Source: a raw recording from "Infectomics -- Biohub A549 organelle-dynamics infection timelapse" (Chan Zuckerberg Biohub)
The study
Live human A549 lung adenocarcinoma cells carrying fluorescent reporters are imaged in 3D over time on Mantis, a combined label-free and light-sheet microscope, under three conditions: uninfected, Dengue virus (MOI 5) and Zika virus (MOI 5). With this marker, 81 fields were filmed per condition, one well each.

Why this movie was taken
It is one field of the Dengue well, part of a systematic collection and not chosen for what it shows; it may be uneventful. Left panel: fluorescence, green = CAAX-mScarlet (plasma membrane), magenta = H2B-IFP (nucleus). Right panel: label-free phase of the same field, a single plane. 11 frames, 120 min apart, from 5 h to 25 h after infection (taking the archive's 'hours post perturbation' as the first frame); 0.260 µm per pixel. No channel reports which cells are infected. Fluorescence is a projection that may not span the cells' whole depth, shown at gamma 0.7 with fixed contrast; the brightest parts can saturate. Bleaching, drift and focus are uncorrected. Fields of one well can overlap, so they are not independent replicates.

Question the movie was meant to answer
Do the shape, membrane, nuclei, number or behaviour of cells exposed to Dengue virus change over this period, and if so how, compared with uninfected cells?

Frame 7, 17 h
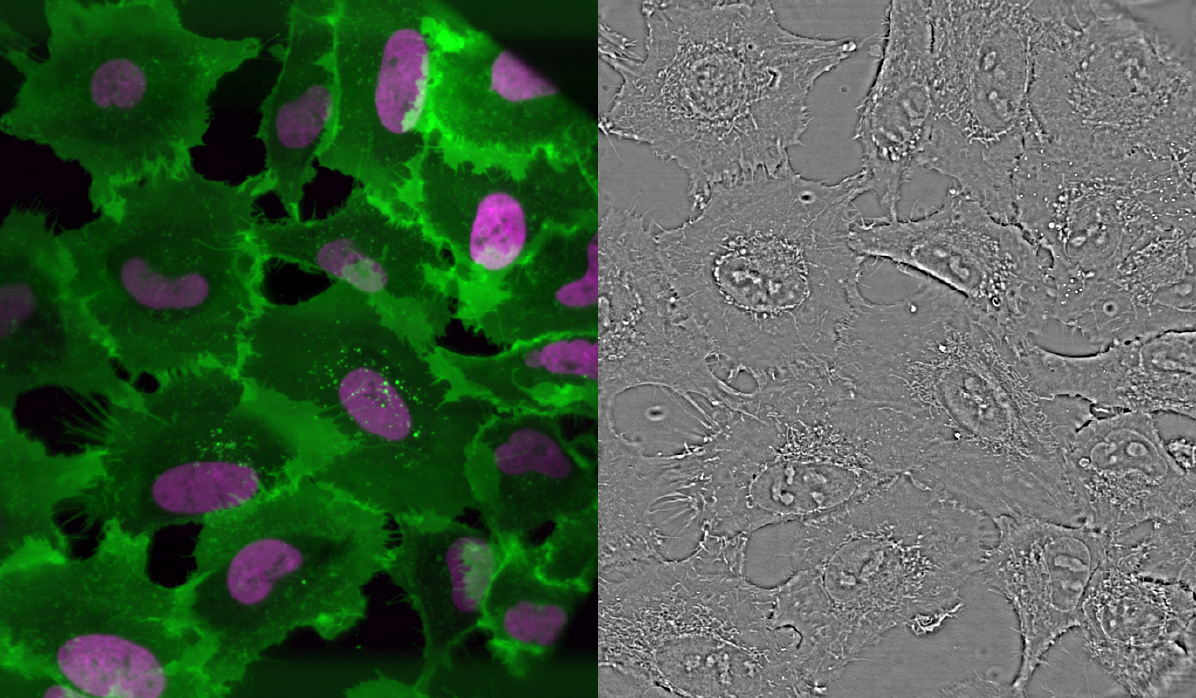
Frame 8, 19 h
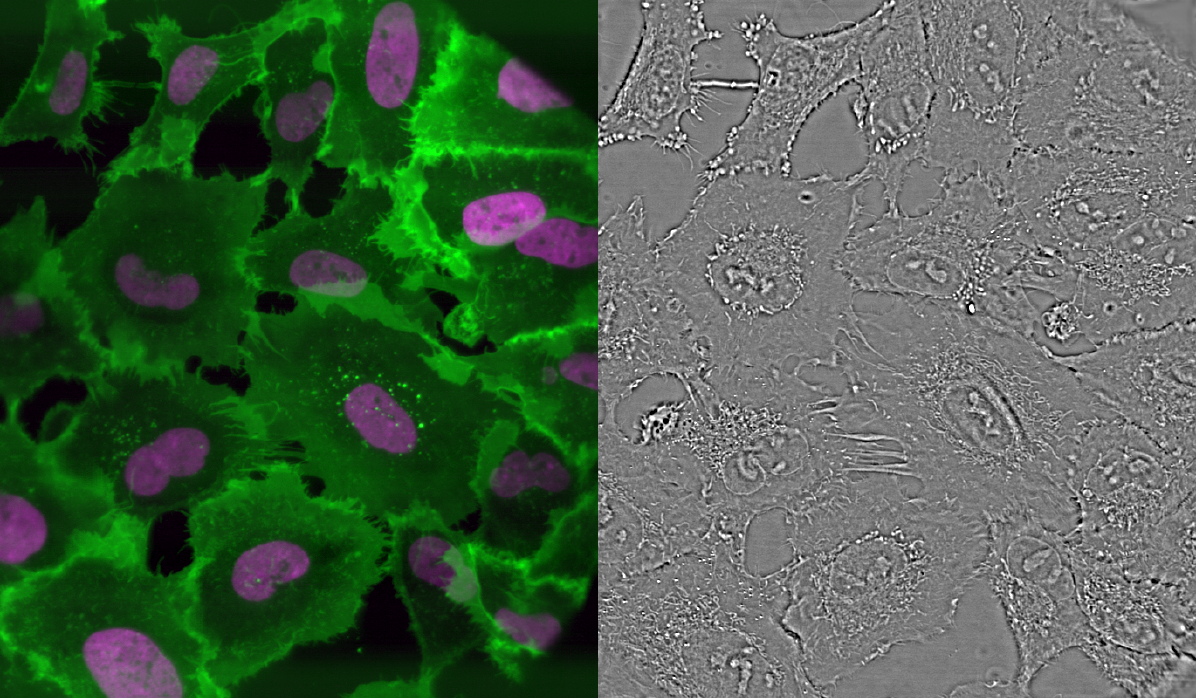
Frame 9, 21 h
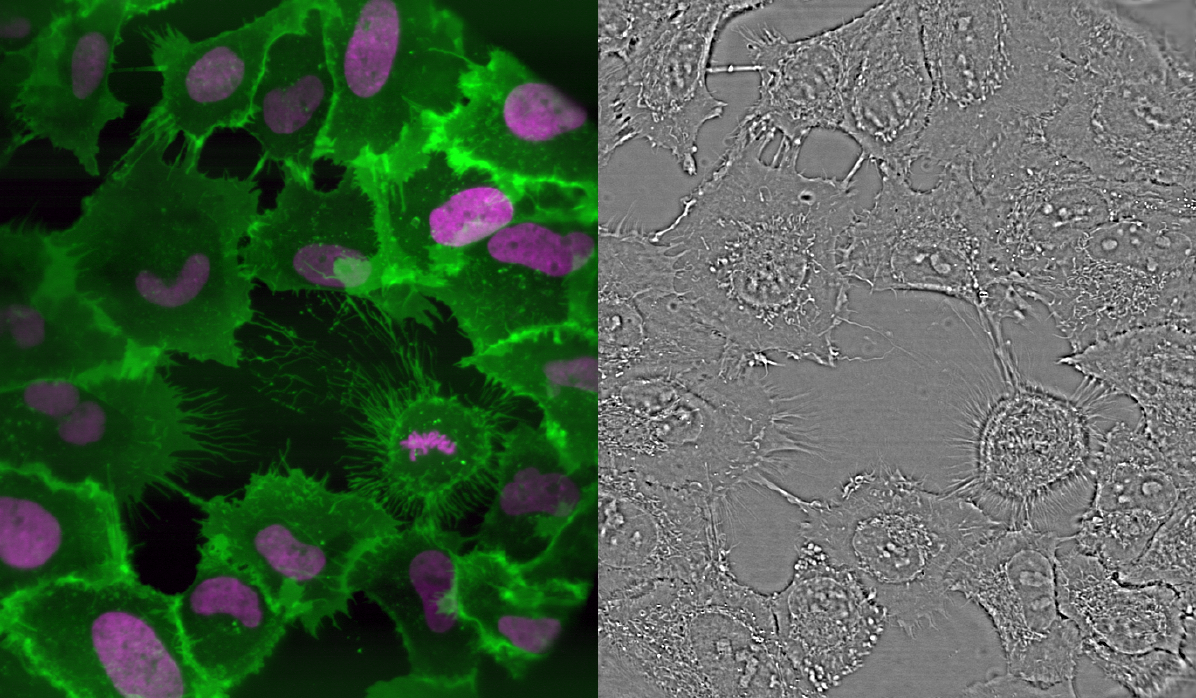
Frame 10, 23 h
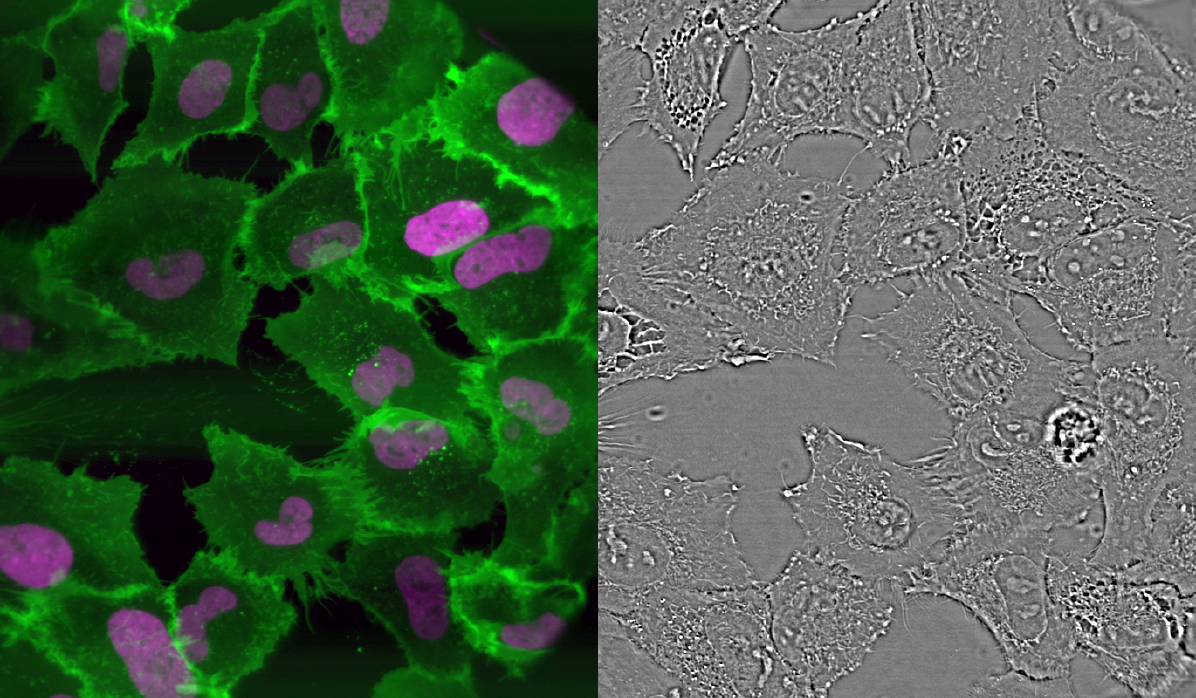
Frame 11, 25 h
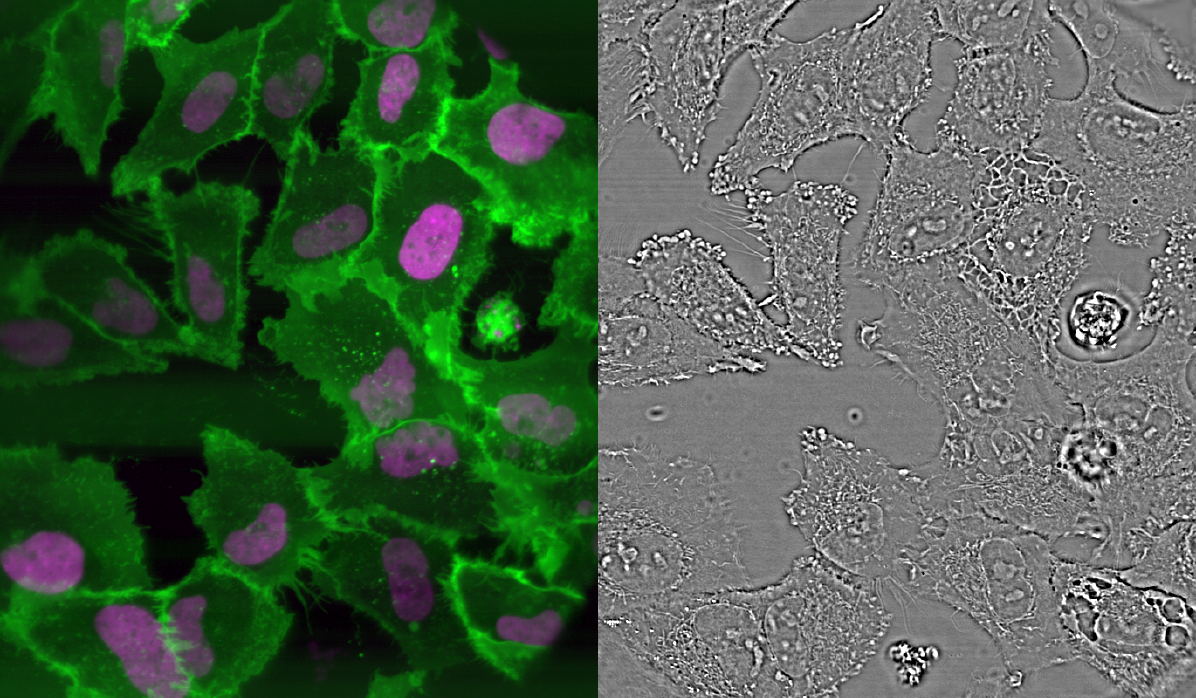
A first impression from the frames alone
Late honeycomb vacuolation appears in separated cells and may reverse within two hours. Seen: phase shows sharp-walled honeycombs of large vacuoles around nuclei, first conspicuous at 23 h. At 25 h they are prominent in different cells, while the first cell and the upper-left sister have largely lost them. The affected cells keep a spread outline and an intact nucleus. Established: macropinosomes, swollen endolysosomes and dilated ER can all look like this, and related Zika virus causes ER-derived vacuolation in some cells. Inference: a reversible late stress response is more interesting than terminal vacuolation. A weak point is that the left-edge cell is only partly in view, so a different cell could occupy that edge at 25 h.

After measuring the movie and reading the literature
Some dengue-exposed cells bubble up, then clear
About a day after dengue virus was added, a few human lung cells filled with large clear bubbles around the nucleus, and two of the six that could be looked at two hours later had clearly lost most of them while staying flat with an intact nucleus; whether the virus caused this was not tested.

Tests that would settle cause and mechanism cannot be run here: viral antigen, organelle labels, replicate wells, the 3D stack, and frames after 25 h. What follows is what the pixels show.

Eight cells in three of three Dengue fields fill with clear perinuclear vacuoles late in the film. Six were vacuolated at 23 h and can be checked at 25 h. Two have clearly lost most of them, one probably has, one is unresolved, and two have not.

The clearest case is in field 005003. Its nucleus and surrounding cytoplasm stay in view: no vacuoles at 19 h, a few at 21 h, a honeycomb with lumina up to about 5 µm at 23 h, small residues at 25 h. Dark area is 10, 29, 67 and 26 µm², and the same dim nucleus is followed throughout. In the main field the upper-left cell does the same (8, 16, 56, 23 µm²). The first reader relied more on a left-edge cell, whose identity is less secure.

Two cells go the other way. The upper-right and lower-right cells had begun by 23 h and have larger vacuoles at 25 h. Cells are staggered, and vacuolation does not always reverse within two hours.

Some measurements disagree. A dark-blob detector shows no fall in the upper-left cell, the enclosed-lumen detector misses most of its vacuoles, and dark area at 25 h stays above its 19 h value. The phase is one plane, so a local height change could hide vacuoles; steady sharpness outside the regions and the graded time course make that unlikely. The fluorescence projection cannot create the phase vacuoles, but it does prevent a real test of whether CAAX lines them.

I saw no honeycomb in two uninfected fields or one Zika field, by unblinded eye. The supporting cluster measure used a setting chosen afterwards. With one well each, a virus cause is inferred.

The record has no analysis. The nearest opened paper is transient endolysosomal vacuolation by BK polyomavirus, with loss over about a day. Zika vacuoles are described as ER-derived and leading to death; Dengue vacuolates blood monocytes and raises ER signal in live cells. Left as new is loss within one two-hour interval in single Dengue-exposed cells. It is a new case of a known kind, from a limited search that could not open the key Zika paper.

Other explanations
1. Endolysosomal or macropinocytic overload by virus, debris or cytokines (about 40%; a version of the main event). For: BK polyomavirus does this transiently, in a fraction of cells and focally around lysed cells; dying cells are present at 23-25 h; CAAX is 2-26% brighter around than in detected lumina in 5 of 6 cells. Against: left-edge cell shows the opposite, and a projection compared with one phase plane is weak evidence. Needed test: dextran, LAMP1, ER label; cannot be run here.
2. Well-level stress unrelated to virus: medium, inoculum, density, edge (about 30%). For: one well each; 005003 is sparse (11-13 nuclei). Against: sparse Zika field shows none, crowded 004005 shows one. Needed test: replicate wells and heat-killed virus; cannot be run.
3. Illumination or imaging schedule alone (under 10%). Against: 0 of 2 uninfected fields under the same schedule.
4. Local height or focus change, or cell swap (about 8% for the two firm cells, about 25% for the left-edge cell). Against: graded rise and fall, nuclear continuity, steady sharpness outside. A local height change needs the 3D stack, not available here.
5. One-way vacuolation towards death: not excluded for the 2 of 6 non-reversing cells or the 2 cells first seen at 25 h; unlikely (under 10%) for the two firm reversals over the interval seen.

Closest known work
NEAREST OPENED: PMC11581322 (passages read). BK polyomavirus causes transient vacuolation in a fraction of renal tubule cells; vacuoles are acidified endolysosomes, obvious at 6-24 h, hardly any at 48 h. Same: transient, partial, without gross cytopathic effect. Differs: virus, dose, cell type, and a culture-level loss over about a day. Left as new: loss within one 2 h interval in single followed cells of a Dengue-exposed well.
PMC6971992 (review, passages read): summarises Monel et al. 2017, Zika ER-derived vacuoles seen by time-lapse and EM, ending in paraptosis-like death. Same: flavivirus, large vacuoles. Differs: Zika, described as terminal. Monel itself (PMC5470047) could not be opened, so reversal there is unchecked.
PMC7508361 (passages read): Zika myoblasts, paraptosis-like vacuolation at 48 h; no reversal in passages read.
PMC9640912 (passages read): live ER reporter, ER signal rises over 20 h of Dengue infection; vacuoles not found in the passages returned.
PMC8121593 (passages read): Dengue raises vacuolated monocytes in blood at 24 h, linked to TNF-alpha; stained cells, no reversal in passages read.
PMC5342458 (review, passages read): separates transient from irreversible vacuolation; SV40 shows both.
PMC8265652 (abstract opening only, not opened): Zika in A549, transient UPR effectors.

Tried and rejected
Dark-blob counting with a rim test and dark-blob density did not separate visible honeycomb cells from texture, and in the upper-left cell the latter rose slightly to 25 h, against my reading; it fails the positive case, so it is reported but not relied on. Enclosed-lumen clustering separates Dengue only at a setting chosen afterwards. Whole-field sharpness rises in uninfected fields too and is not a vacuole measure. The earlier nuclear mask for 005003 merged with a neighbour at 25 h; redone in a check. My first reading that CAAX argues against plasma-membrane-derived walls was withdrawn: walls are brighter in 5 of 6 cells. Moving boxes in a check were hand-placed. Visual scoring was not blind.

